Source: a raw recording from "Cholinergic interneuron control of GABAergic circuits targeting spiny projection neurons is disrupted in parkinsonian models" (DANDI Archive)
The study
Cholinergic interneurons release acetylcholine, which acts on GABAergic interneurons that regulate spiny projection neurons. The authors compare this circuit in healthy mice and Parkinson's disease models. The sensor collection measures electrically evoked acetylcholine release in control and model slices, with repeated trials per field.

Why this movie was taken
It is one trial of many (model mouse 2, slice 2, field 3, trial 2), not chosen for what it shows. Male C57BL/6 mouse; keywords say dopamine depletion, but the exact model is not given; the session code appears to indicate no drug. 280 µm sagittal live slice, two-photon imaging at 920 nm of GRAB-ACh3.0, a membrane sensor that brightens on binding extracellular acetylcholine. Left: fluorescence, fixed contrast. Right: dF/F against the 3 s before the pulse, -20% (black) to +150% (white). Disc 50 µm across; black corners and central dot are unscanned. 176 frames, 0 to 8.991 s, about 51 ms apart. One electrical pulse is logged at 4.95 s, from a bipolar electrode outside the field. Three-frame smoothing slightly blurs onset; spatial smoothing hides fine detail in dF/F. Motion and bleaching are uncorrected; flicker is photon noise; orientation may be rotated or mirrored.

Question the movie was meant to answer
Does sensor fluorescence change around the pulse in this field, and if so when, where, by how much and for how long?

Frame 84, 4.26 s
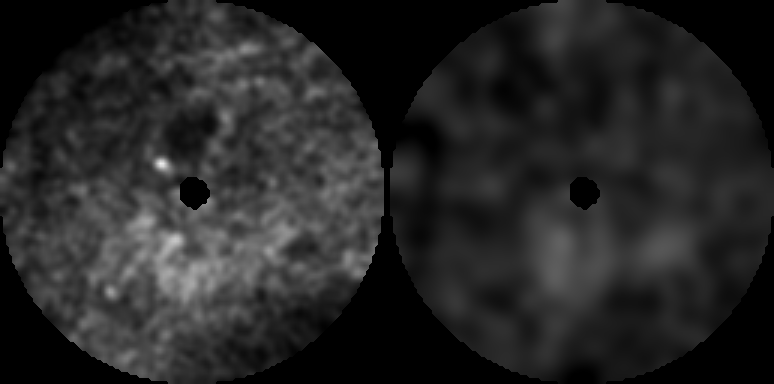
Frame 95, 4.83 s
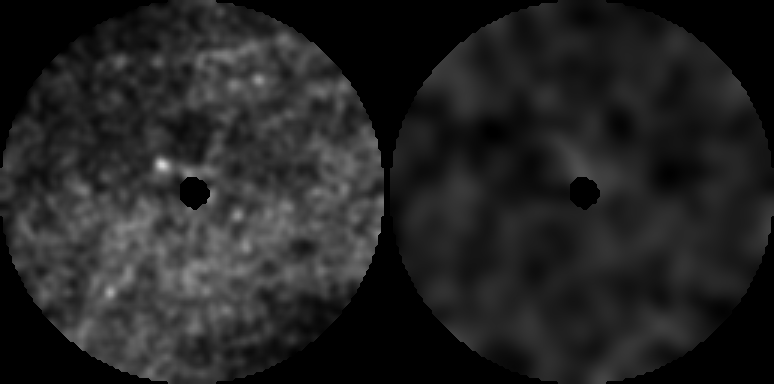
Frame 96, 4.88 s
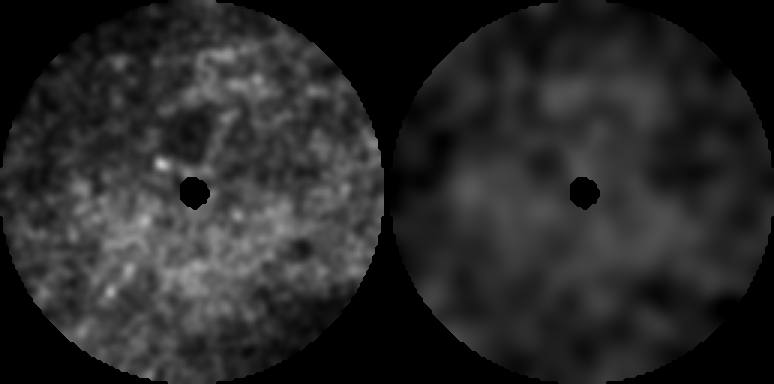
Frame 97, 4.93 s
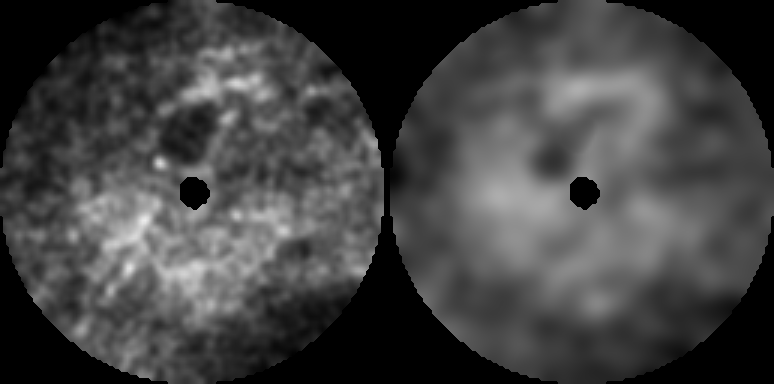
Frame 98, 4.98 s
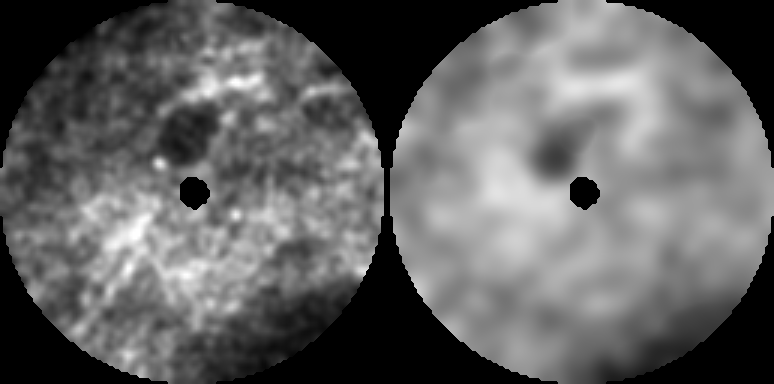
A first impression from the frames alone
Local acetylcholine event about 0.7 s before the pulse, with no logged trigger. Seen: GRAB-ACh3.0 brightens in a patch about 10 µm across at 4.26 s, forms a 25-30 µm band by 4.37 s and is largely gone by 4.7 s. It also shows in raw fluorescence while the speck and large gap hold position. Known: cholinergic interneurons often fire spontaneously in slices. Inference: one axon's branches, or a few neighbouring axons, discharged together, so tonic release in this tissue may arrive as discrete local packets. The timing relative to the pulse could be chance or tied to the acquisition sequence.

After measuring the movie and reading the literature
Spontaneous local acetylcholine-sensor flash before the pulse
About 0.7 seconds before the electrical pulse, a patch of this brain slice at least 30 by 11-16 micrometres brightened by about a third for roughly half a second, most likely a spontaneous local release of acetylcholine; one of five other movies shows a similar flash at an unrelated time.

Striatal cholinergic interneurons fire on their own in slices, so acetylcholine sensors might show release without any stimulus. The tests that would prove this (a dead sensor, an antagonist, tetrodotoxin, other trials of the same field) are not available here, so acetylcholine is inferred.

What is seen: from 4.21 s, 0.7 s before the pulse, a patch of neuropil about 30 um long and 11-16 um wide, reaching the rim, brightens by 32% while the rest of the disc stays within about 1% of baseline. It is far above noise (z = 20.6) and fades with a time constant of 0.24-0.29 s, close to the evoked 0.26-0.34 s. The fine texture inside the patch keeps its pattern and gains contrast, whereas simulated blur loses contrast; there is no shift. Three-frame and spatial smoothing blur onset and inflate size but cannot create it.

One of five other movies has a like event, in another model mouse: +25%, about 27 x 15 um, at 11.46 s, long after the pulse. Four have none, although 93-100% of spiked-in 20% events are recovered. The different clock times argue against an acquisition artefact.

One part of the first reading needs correcting. The patch seems to grow outward, but in six of six movies the pulse response also appears first at the centre, about 48 ms before the rim, which fits spiral scanning. After removing that lag the link between onset and distance is gone (0.59 to 0.17; 0.74 to -0.17). No spread is shown; fast spread is not excluded.

The best explanation is spontaneous local acetylcholine release (about 85%; 2 of 6 movies). One axon or several cannot be told. 'Tonic release arrives as packets' is not supported: two events in 46 s (2.6 per minute, interval 0.3-9.4) is far below the firing rate of even one pacemaking interneuron, so these are rare large events over an unseen tone. Against a tidy reading, texture gain is smaller than the mean rise, so part of the signal may be diffuse or out of focus. No disease effect is claimed: none in 12.7 s of control is expected 47% of the time.

The source paper's passages cover evoked release, averaged over trials; here the event falls inside its 1 s baseline and lowers the evoked peak from 0.93 to 0.86. Spontaneous acetylcholine events in slices are already in print: PMC13174615 cites Liu et al. 2022 (original not open), and PMC10611775 reports rare spontaneous dopamine events. This is a clean new example, not a new phenomenon.

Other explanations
1. Acquisition or stimulator artefact (about 3%): against, 5 of 5 other movies silent at 4.3 s, local, second case at 11.46 s; for, the other trials of this field were not seen. 2. Motion, focus or drifting matter (about 3%): against, no shift, texture correlation kept and contrast raised where blur would lower it; for, the texture gain (about +14% relative to quiet) is below the mean rise, so part of the signal is smooth or out of focus. 3. Autofluorescence or another ligand (about 6%): no control sensor; evoked-like kinetics argue against it weakly. 4. Display processing or photon noise (<1%): z 20.6 and 15.7. 5. Travelling wave: not shown; apparent growth matches scan order, but the onset-slope noise is 1.5-2.2 ms/um, so only slow spread would have been caught. 6. Sources inside the main explanation (burst of one axon, coincident axons, axon-born spikes, slice injury) cannot be separated.

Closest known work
Nearest opened: PMC13174615 states, citing Liu et al. 2022, that slice imaging shows spontaneous ACh events spreading 3-4x less than the dopamine events that follow. Same kind of event and preparation; what is left here is an example with size and kinetics in parkinsonian-model tissue. PMC9081985 (Liu et al. 2022): tried, not in the open collection, known to me only through that citation. PMC10611775 (opened): spontaneous dopamine events in slices about once a minute per two-photon field, single interneurons can drive dopamine release, GRAB-ACh3.0 waves in vivo; differs in sensor in slice and scale in vivo. PMC12711930 (opened): heterogeneous ACh signals in 50 um tiles in behaving mice. PMC8878708 (opened): model with sharp ACh peaks near release sites over a slow envelope. PMC11976267 (opened): no spontaneous ACh imaging in the passages found.

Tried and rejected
Spread or wave: not shown after scan-lag correction. Lock to the acquisition clock: against, 069 event and 5 of 5 quiet at 4.3 s. Focus change: rejected by texture test with simulated controls. Occlusion of the evoked response: none seen, not testable. A check crashed and used a baseline that included the event; superseded by a check. Injection test for 069 too noisy. Loose 15%-area detector gave many noise hits. Ten searches (16-18, 21-23, 25-27, 29) found no open paper on spontaneous GRAB-ACh events in parkinsonian slices; they match titles and abstracts only.

